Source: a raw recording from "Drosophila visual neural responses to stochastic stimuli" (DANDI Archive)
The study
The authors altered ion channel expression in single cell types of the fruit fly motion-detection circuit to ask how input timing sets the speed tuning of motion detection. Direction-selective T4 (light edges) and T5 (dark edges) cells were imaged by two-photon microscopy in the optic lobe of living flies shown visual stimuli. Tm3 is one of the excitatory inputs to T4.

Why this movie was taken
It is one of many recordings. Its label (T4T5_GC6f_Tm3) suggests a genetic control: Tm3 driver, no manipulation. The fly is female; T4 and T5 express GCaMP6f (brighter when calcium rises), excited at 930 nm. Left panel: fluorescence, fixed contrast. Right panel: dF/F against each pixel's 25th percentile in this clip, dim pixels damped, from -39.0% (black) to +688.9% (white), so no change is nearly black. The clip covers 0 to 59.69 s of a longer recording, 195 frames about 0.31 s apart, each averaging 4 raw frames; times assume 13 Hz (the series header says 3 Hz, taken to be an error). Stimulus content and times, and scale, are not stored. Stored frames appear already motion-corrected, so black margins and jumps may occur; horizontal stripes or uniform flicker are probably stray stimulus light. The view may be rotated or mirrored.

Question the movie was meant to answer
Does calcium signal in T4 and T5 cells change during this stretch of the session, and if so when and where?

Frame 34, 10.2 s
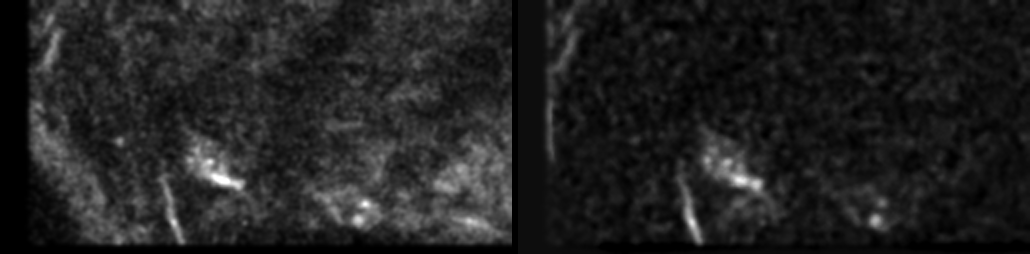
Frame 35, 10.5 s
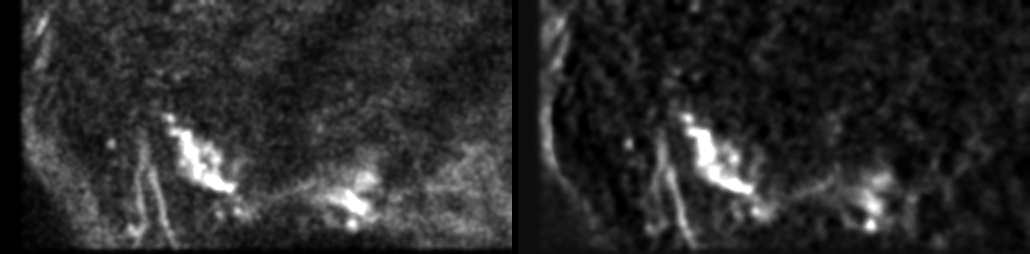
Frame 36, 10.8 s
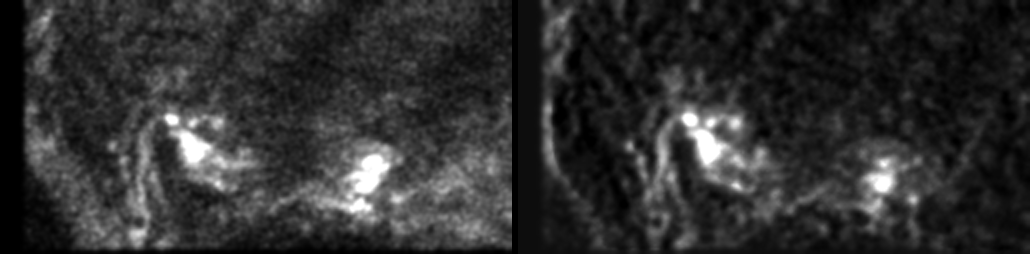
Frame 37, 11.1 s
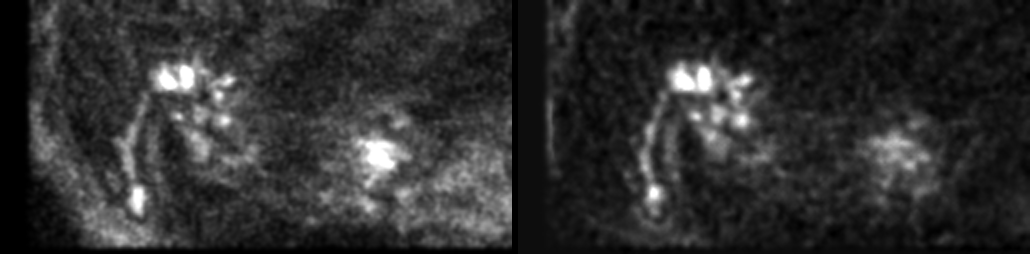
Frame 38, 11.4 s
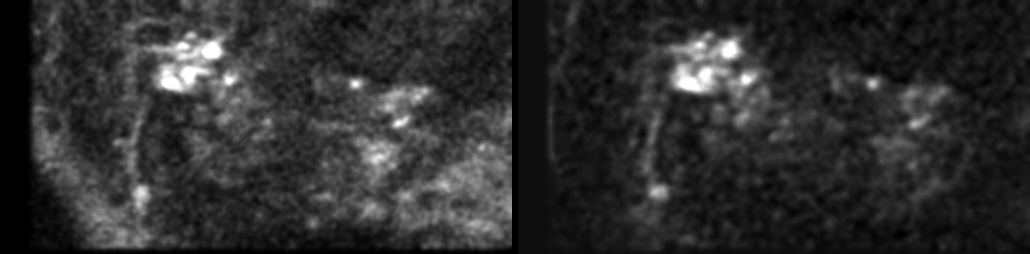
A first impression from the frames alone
Responses follow a rhythm of about 12 s that reads as two edge polarities in each of two opposite directions, repeating after about 48 s. Seen: strong activity falls near 10.5, 22.8, 35.5, 46-48 and 58.5 s. The corner glow rises, falls, rises, falls and rises at those times. Travel is outward in the first two, inward at 34-36 s, and from margin to opposite border at 46-48 s. The 58.5 s pattern returns to the 10.2 s neurites. Inference: bright then dark edge one way, bright then dark edge the other way, then repeat. This would recover the missing stimulus schedule from the tissue and let each episode be assigned provisionally to T4 or T5. It also exposes activity that does not fit the schedule. The last cycle is incomplete and the fourth direction rests on two sites.

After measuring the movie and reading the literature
Fly motion cells reveal the hidden stimulus schedule
In five of six flies, leaked screen light and waves of activity in motion-detecting cells fit a bright then a dark edge sweeping one way and the same pair sweeping back, and in all six the first pattern returns about 48 seconds later, as expected of a routine moving-edge test.

Two tests the claim needs could not be run: comparison with the stimulus log, and a 48 s test through the rest of the session. A third, whether pixels keep their light or dark preference, came out negative in the main fly (p 0.22) and positive in 3 of 6 flies. Assigning episodes to T4 or T5 therefore rests mainly on screen polarity and textbook knowledge.

What is seen is a clock shared by screen and tissue. In the main fly, corner glow alternates between about 24 and 66 units, ramping from about 8, 20, 32, 44 and 56 s, with autocorrelation +0.86 at 24.3 s. It stays high while tissue is silent, so it is leaked light. Activity peaks at 10.8, 22.8, 35.7, 46.5 and 58.5 s; the fourth is weak. All six flies share the timing.

Across the field, the order of firing is the same in episodes 1 and 2, the same in 3 and 4, and reversed between 1 and 3, in 5 of 6 flies (main +0.75, +0.72, -0.63). Fly other4 shows no consistent order. Episode 2 against 4 is ambiguous in the main fly: reversed in one analysis, not in two others. Small patches did not reveal direction. Direction preference agrees between light and dark pairs in 4 of 6 flies.

The closing seconds best match the pattern 48 s earlier in all six flies, tied with 36 s in the main one, where that is the dark edge moving the same way. Its 58.5 s frame matches 10.2 s at r 0.83. One neurite there rises at each of three brightenings and at neither darkening.

Processing could not plausibly create this. Four-frame averaging limits timing to 0.3 s; the dF/F baseline was bypassed by repeating the analysis on the fluorescence panel. Motion correction leaves image jumps at 32-34 s. A single optical plane hides cells above and below, and the 59.7 s excerpt is why the repeat is short. Blurring inflates pixel counts, so flies are the unit.

The best reading is light then dark edge one way, light then dark edge back, then repeat. Edges rather than wide stripes, cell type and absolute direction are inferred. Activity at 26-32 s does not fit and is unexplained. The claim covers six control recordings only.

The nearest opened paper, PMC13211874, states that T4/T5 sessions start with ON and OFF edges to choose regions. The source paper could not be opened. The finding is ordinary; what remains is a practical way to label this unlogged stretch.

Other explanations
1. Full-field flashes or brightness ramps without motion (0.03). For: the glow alone would look the same; other4 shows no clear direction. Against: field-wide order reverses between episodes 1 and 3 in 5 of 6 flies.
2. Spontaneous activity or fly movement as the cause of the rhythm (<0.01). Against: the same times in 6 of 6 flies. Movement does displace the main image at 32-34 s and may add to activity there.
3. Glow is GCaMP signal (<0.02). Against: high at 13-20 and 37-44 s with almost no active pixels.
4. A longer cycle that revisits the first edge at 56 s (0.05). For: only 3.7 s of one repeat is seen, and the main fly's pooled match ties with 36 s. Against: best lag is 48 s in 6 of 6, with the same order.
5. Very wide drifting stripes rather than single edges (0.05). Against: about 6 s quiet holds between single sweeps. Not formally excluded.

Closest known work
Nearest, opened: PMC13211874, another laboratory: T4/T5 recordings 'always started by showing ON and OFF edges moving into four directions', at 20 deg/s, to pick regions by polarity, direction and lobula plate layer. Same: an opening edge stimulus. Differs: four directions in pseudorandom order on another rig, with a known log. Left as new: only that this archive's missing schedule for this stretch can be read back from the pixels.
PMC5047565 (opened, passages): motion directions activate separate lobula plate layers of T4/T5 terminals. Differs: gratings, no polarity, no schedule recovery.
PMC5582866 (abstract only): T4 for ON and T5 for OFF, four cardinal subtypes; supports the assignment.
PMC8371135 (keyword search, one passage): full-field flashes only in what was seen.

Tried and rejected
'Darkest 4%' glow region failed in the main movie because it sat on a moving edge; hand-placed corners were used. Ten-second windows let the 26-32 s activity leak into ep2, so arrival order was repeated with 7 s windows on the fluorescence panel. Small-patch arrival order was uninformative or contrary and stopped with an error after three movies. The circular-shift window test was not significant in any fly (p 0.06-0.13). Other amplitude-map comparisons also split: opposite-direction light episodes overlap less than same-direction ones in main, other2 and other3, but more in other4 and other5 and equally in other6; ep3-4 overlap exceeds ep2-4 only in other2 and other3. The adjacent bands of a check were judged by eye in three flies. Arrival sums vary less than differences for ep1-3 in 5 of 6, not other4. Ep1-4 reversal by pixel rho holds in 3 of 6 (other2 +0.02, other3 +0.09, other4 +0.31). Searches 12, 13, 16, 17, 19, 20, 27 and 28 found no paper recovering a schedule from stray light.

